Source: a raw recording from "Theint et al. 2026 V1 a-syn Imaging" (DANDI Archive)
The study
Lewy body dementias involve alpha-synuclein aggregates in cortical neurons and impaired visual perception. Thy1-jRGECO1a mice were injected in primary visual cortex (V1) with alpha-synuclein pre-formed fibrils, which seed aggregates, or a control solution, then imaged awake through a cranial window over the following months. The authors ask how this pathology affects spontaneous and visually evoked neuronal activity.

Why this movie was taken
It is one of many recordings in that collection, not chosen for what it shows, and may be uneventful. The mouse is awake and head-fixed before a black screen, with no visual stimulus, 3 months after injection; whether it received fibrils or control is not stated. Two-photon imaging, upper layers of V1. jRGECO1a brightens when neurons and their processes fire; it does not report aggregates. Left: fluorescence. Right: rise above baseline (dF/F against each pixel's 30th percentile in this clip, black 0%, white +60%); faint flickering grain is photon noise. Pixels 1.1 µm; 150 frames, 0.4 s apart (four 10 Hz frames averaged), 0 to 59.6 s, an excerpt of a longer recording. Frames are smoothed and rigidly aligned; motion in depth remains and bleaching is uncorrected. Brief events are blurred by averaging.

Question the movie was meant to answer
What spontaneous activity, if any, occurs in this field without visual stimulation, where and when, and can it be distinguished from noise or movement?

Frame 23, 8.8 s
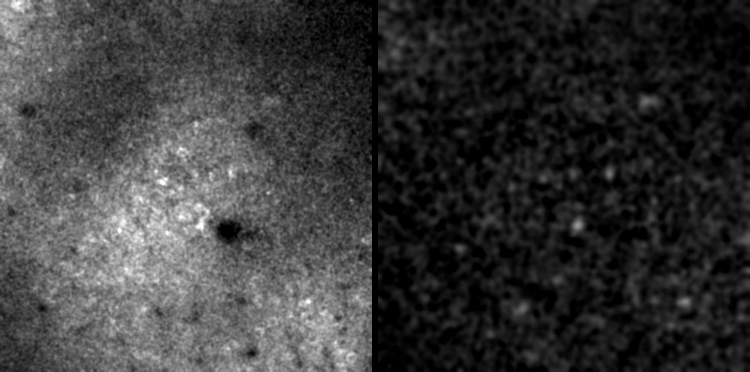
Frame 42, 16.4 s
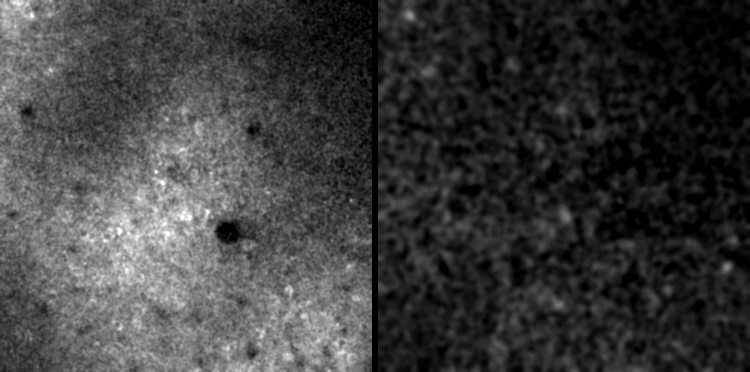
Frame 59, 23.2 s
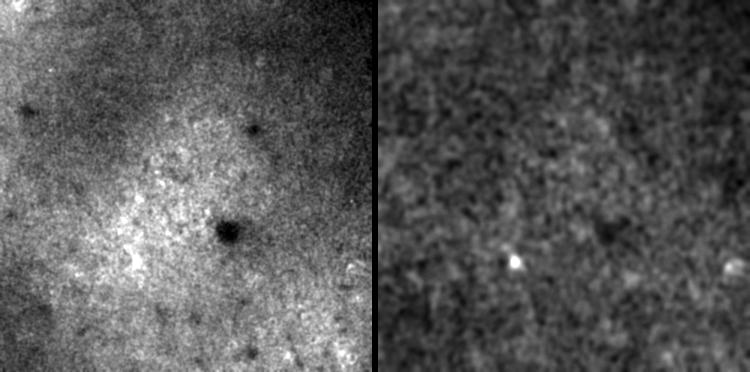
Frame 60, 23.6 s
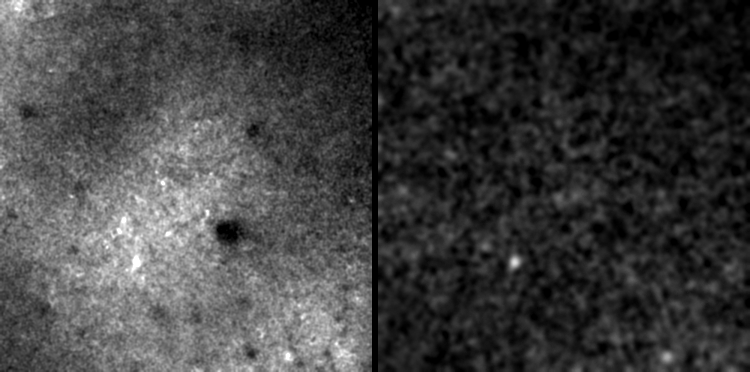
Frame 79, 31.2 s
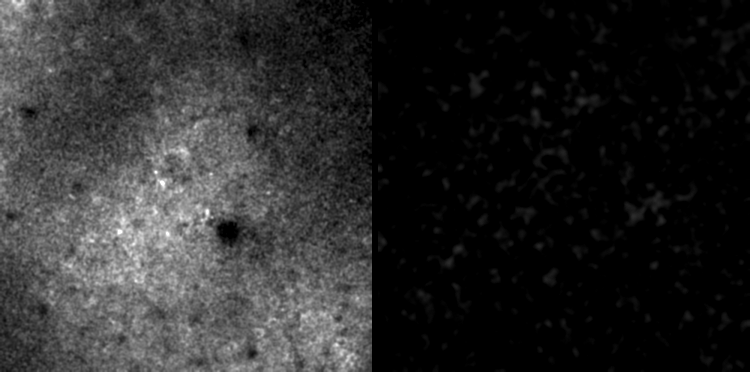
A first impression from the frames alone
About six separate profiles rise in one frame while the neuropil is only modestly raised. Seen: at 16.8 s confined rises appear together at widely separated sites, and the neuropil rise is ordinary. The notes mention only the lower-edge cell here. Two of the sites also rise at other times: the lower-edge cell at 4.8 and 20.4 s, and the lower-side site at 3.2, 18.4 and 54.4 s. Notes 3 and 12 describe similar coincidences at 14.8 and 38.4 s. Inference: a small group of pyramidal cells or processes may fire together without a large neuropil volley, which would be a different mode from the field-wide lifts. The main rival is a brief depth shift, because a ring and a round profile become unusually clear in the same frame.

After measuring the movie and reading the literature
Several V1 cells brighten together, an ordinary event
In the visual cortex of an awake mouse facing a black screen, eight scattered spots, most of them cell-sized, brightened in the same 0.4-second frame; they are probably neurons active together, a known kind of event and one of ten similar frames in this minute, but a small shift in focus cannot be ruled out.

What could not be tested comes first. There is no z-stack, behaviour channel or native 10 Hz data, so a focus shift is not excluded and 'together' means within one 0.4 s average.

At 16.8 s an awake mouse facing a black screen shows eight scattered V1 sites brightening in one frame. The rises are real: eight sites exceed z 4.5 and none falls, and over the minute positive peaks outnumber negative ones 468 to 8. In the six sites the reader named, cores rise 29-51% and surroundings 4-14%, while overall brightness is ordinary.

Are these cells firing, or coming into focus? Evidence points both ways. Frame 43 has the lowest contrast of resident bright dots of all 150 frames, and fine detail is lost while coarse structure is not. The two partial repeats of the group, at 3.6 s (four of eight) and 14.0 s (five of eight), also fall in the lowest-contrast fifth. Against a focus shift, three of the eight are rings already visible in the clip median that brighten in place, as a nuclear-excluded indicator predicts. All eight rise in at least one better-focused frame, seven of eight are not clearly raised in the other low-contrast frames when frame 10 is set aside, and nothing dims focally. I infer, at about 65%, that most of the eight are neurons that became active together; the upper-edge profile is the least certain.

The coincidence is one of a class. Ten of 150 frames have seven or more new onsets, against about three expected under local jitter, and seven of those ten lie outside the low-contrast fifth. So co-activation in this field exceeds chance, and focus alone does not account for the class. Frame 43 by itself ranks fifth and is not significant (P = 0.06-0.10). The group's members coincide elsewhere more than jitter predicts (six brief sites: five pairs against about one), but the numbers are tiny and members were chosen afterwards. With gratings in the same field, no more than two of eight were active together.

All five other movies exceed circular shuffles, and site count rises with mean brightness in six of six. This argues against the reader's separate mode and for a continuum with field-wide lifts.

Small co-active groups in spontaneous awake V1 are already reported in PMC8376248; this is another instance. The source paper could not be opened and the treatment is not stated, so nothing can be said about pathology. Overall: a real event, probably neuronal, of a known kind and low interest.

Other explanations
1) Brief depth shift (about 20% as main cause; more likely as a contributor at the upper-edge profile, which is weak in the median). FOR: resident bright dots have their lowest contrast of all 150 frames (0.88, z -2.4); gain falls to 0.89 and 0.86 at 0.05-0.12 cycles/px but not at coarser scales; structural correlation is among the lowest (rank 3); both partial repeats are low-contrast frames, and onsets are slightly more frequent in the low-contrast fifth (2.87 vs 2.25; r = -0.18); 166,299 is raised in other low-contrast frames (mean z 1.68 without frame 10). AGAINST: 7 of 8 sites are not clearly raised in the other low-contrast frames without frame 10 (mean z -0.7 to 0.6); all 8 rise in some better-focused frame, and 7 of the 10 high-count frames lie outside the low-contrast fifth; no focal dimming; rings brighten in place; local displacement is small (rank 141 of 150). Lateral movement within the four averaged frames would also blur fine detail without making soma-sized rises. 2) Chance overlap of independently active cells in a busy period (about 30% for frame 43 alone; compatible with real firing): P = 0.06-0.10. 3) Photon noise or display scaling: rejected, 468:8 peaks. 4) Neuropil spill: rejected for 6 of 6 named sites.

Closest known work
Nearest: PMC8376248 (opened passages): two-photon imaging of L2/3 V1 in awake mice finds ensembles in spontaneous activity, tested against circular-shift surrogates. Same: small scattered groups co-active within a frame, beyond shuffles. Differs: GCaMP6, static blue screen, many sessions, 81 ms frames, locomotion recorded. Left as new here: only another instance, with jRGECO1a and a black screen. PMC8643497 (opened passages): fibril-seeded mice, awake S1; pairwise correlation raised during whisking, not during stationary epochs; other area, seeding site and indicator. PMC6181368 (opened passages): Thy1-jRGECO1a lines, nuclear-excluded indicator, V1 imaged under anaesthesia. PMC7318612 (opened passages): somata change relatively little with a few microns of axial motion. PMC4338011 (opening only): spontaneous V1 correlations awake vs anaesthetised.

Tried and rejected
A check returned no output and was rerun in lighter form. Principal components gave no strong depth axis (first component 1.3% of variance). Vessel darkness in frame 43 is unremarkable. rec_16235712 could not serve as another depth because the field differs. My earlier statement that frame 36 has normal contrast was wrong: after regressing out brightness it ranks 30 of 150. The circular-shift recurrence P (0.0004) was inflated by bursts and a falling event rate, and is replaced by the onset-only jitter test. Processing: averaging four 10 Hz frames can merge events up to 0.4 s apart and blur movement; it cannot create a rise, but it can create apparent simultaneity. Rigid alignment leaves depth motion. The 60 s excerpt prevents testing recurrence across the session.

